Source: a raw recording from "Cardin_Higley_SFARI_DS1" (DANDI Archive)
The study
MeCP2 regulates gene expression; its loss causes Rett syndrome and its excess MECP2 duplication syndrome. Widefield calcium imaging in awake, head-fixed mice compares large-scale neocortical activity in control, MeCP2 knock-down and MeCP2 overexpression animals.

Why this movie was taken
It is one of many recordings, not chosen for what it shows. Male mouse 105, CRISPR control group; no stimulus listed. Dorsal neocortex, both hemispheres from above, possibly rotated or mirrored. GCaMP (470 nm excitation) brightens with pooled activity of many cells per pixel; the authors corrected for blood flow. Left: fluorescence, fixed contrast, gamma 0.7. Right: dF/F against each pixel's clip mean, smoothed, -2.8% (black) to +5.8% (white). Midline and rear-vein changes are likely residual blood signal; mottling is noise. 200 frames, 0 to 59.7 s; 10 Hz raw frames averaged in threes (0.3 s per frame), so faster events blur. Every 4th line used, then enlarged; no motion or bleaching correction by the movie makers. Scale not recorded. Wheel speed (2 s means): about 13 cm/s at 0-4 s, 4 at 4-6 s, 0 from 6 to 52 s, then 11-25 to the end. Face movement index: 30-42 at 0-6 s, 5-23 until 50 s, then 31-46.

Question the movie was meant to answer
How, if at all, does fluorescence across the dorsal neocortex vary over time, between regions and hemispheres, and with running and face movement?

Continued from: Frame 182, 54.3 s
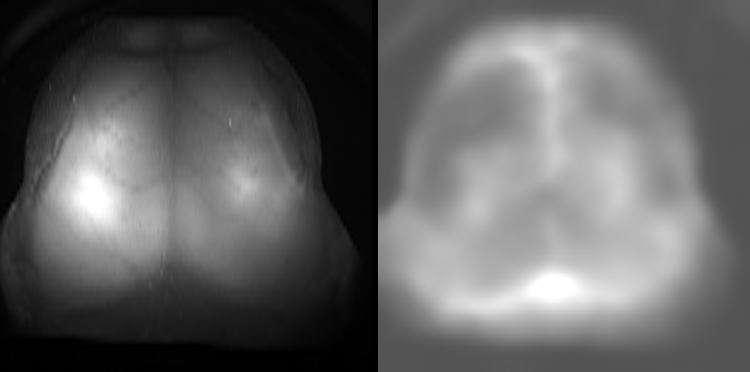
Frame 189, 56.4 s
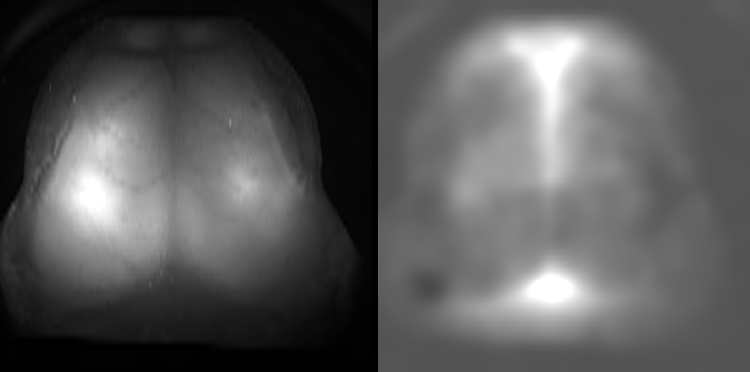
The mouse's cortex is losing much of its running-onset activation while it keeps running, so most of the surge behaves like a response to starting rather than a steady level set by locomotion. The paired central foci, probably limb somatosensory cortex, and the posterolateral territories hold until about 54.9-55.2 s. By 55.8 s they are flattening, and by 56.4 s the sheet averages about +1.3%, roughly a third of its peak. The central territory of the hemisphere with brighter raw fluorescence lasts longest, while a posterolateral patch behind it, perhaps visual cortex, falls to about its mean or below. Sensory adaptation, recruited inhibition or waning noradrenergic drive could all damp the response despite continued limb feedback: in other mice noradrenergic axons decay after walking begins while cholinergic axons stay active (PMC5105162). Face movement also falls at about 56 s, so part of the decline may follow reduced whisking. This supports the opening suggestion that an onset response could already have faded before the clip.

The rear confluence collapses at 54.6 s but recovers by 54.9 s, then stays bright with the frontal midline as cortex fades. Its persistence suggests a sustained running-related blood change, with faster pressure or volume flicker on top.

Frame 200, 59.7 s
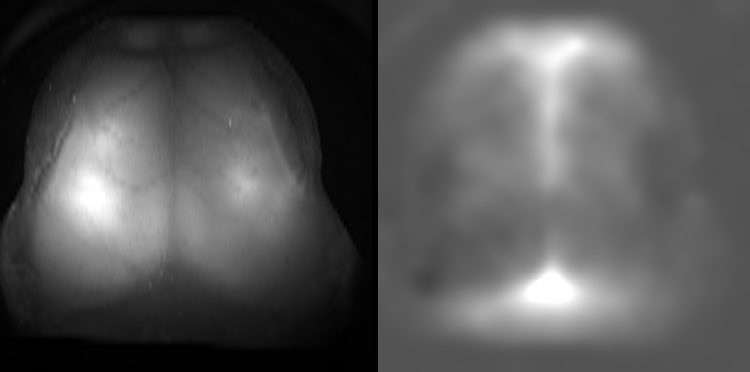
The mouse keeps running, yet its cortex settles not at its clip mean but on a modest plateau about 1% above it. One partial revival interrupts the decline: at 57.0 s the central, probably limb somatosensory, territory strengthens again in the hemisphere with brighter raw fluorescence, with a weaker counterpart opposite, and by 57.6 s both sides match more closely. Changing stride or limb feedback could re-excite them. From 58.5 s the mean stays near +1%: central and frontal areas remain about 1-1.5% up, while far-lateral, probably barrel, cortex lies near its mean. Wheel speed roughly doubles in these last 2 s without a new surge, so the cortex does not simply follow speed. In other mice, activation likewise diminishes from starting to steady walking but stays largest in somatosensory cortex (PMC10120783, preprint). Adaptation and inhibition probably restrain firing against continuing limb feedback and arousal.

The rear confluence expands at 57.6 s as the whole sheet brightens and stays strong at the end, so blood signal probably inflates both the revival and part of the plateau.

The layout, with lateral cortex lowest and a bright midline, resembles the opening run, but the level is about 1% higher. That supports a transient onset response on top of a smaller residual rise, which may still be fading.

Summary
The dorsal neocortex of this control mouse behaves as a coupled sheet: thalamic input, callosal axons and arousal neuromodulators probably raise and lower excitability in both hemispheres together, while local networks add regional patterns. GCaMP reports the pooled result. During the opening run (0-4 s) most cortex sits near its clip mean. After the wheel stops, activity falls to its deepest lows (about -2% at 7.8 and 10.2 s), strongest in central, probably limb somatosensory, cortex. Shallower lows follow (12.6, 19.8, 30.3 s), broken by brief activations with changing emphasis: posterior at 11.1 and 14.1 s; frontolateral at 21.0 and 23.4 s; a wave from posterior (25.2 s) through central to frontal cortex (26.7 s); lateral and frontomedial at 32.1 s; broad at 36.0-36.3 s, gone within a second; and frontolateral at 38.1, 40.5 and 43.8 s. Around 50.4 s, as face movement increases, central and posterior cortex rises, spreading by 51.6 s. Near running onset (51.9 s) GCaMP surges over nearly the whole sheet, strongest in paired central foci (about +5%). It fades from about 55 s, revives partly at 57 s and ends on a plateau near +1% while running continues to 59.7 s. Sinus and rear-confluence signals, strong in both runs, are probably blood-related, since the brain and vessels do not visibly shift.

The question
This movie answers it partly. Fluorescence varies over seconds, mostly together across hemispheres (their means correlate at about 0.96 during stillness, a figure that shared blood signal could raise), with brief side differences (4.8, 11.1, 30.3, 53.7 s). Regions differ: frontolateral areas rise at 23.4 s, posterior ones at 25.5 s, and central foci lead at 51.9 s. The strongest activation accompanies the return of face movement and running, but swings, including the 36 s burst, occur without running. Running level is not fixed: about 0% in the opening run, +3.6% just after the start and +1% at the end, when speed is highest. In stillness, mean activity does not track the 2 s face index, although posterior-favoured bursts tend to fall in bins with more face movement. One observed start, 2 s behavioural means and residual blood signal leave timing, cause and true size unresolved. One control animal cannot address MeCP2.

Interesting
1. The start response falls to about a third of its peak within 5 s, leaving a plateau while running continues. Two other control recordings of this dataset (mice 107 and 01) also show paired central foci at running onset and a smaller response later in the run. Adaptation, inhibition or waning noradrenergic drive (which decays after walking onset in other mice, PMC5105162) could explain it. Fairly sure of the fade, unsure of its cause, since face movement also falls and blood signal overlaps; even inert GFP can brighten at locomotion onset (PMC12119086). Test: average many onsets, with noradrenaline and acetylcholine sensors and a GFP control.

2. The still cortex revisits frontolateral (21.0, 38.1, 40.5, 43.8 s) and posterior (11.1, 14.1, 25.5, 50.4 s) patterns, suggesting a small set of preferred networks. The posterior ones go with more face movement (rank correlation about 0.5 over 22 still bins, exploratory). Moderately sure of the patterns, unsure of the movement link. Test: cluster patterns across sessions against high-speed face video, then silence callosal or thalamic input.

3. The cortex is lowest in the seconds after stopping, especially in the central territory that leads at running onset; the same territory also drops after stopping in mice 107 and 01. Loss of limb feedback, post-activity depression or falling arousal could cause it, and residual blood signal could deepen it. Moderately sure of the dip. Test: align many stops, with electrodes in limb somatosensory cortex and blood volume measured at the same sites.

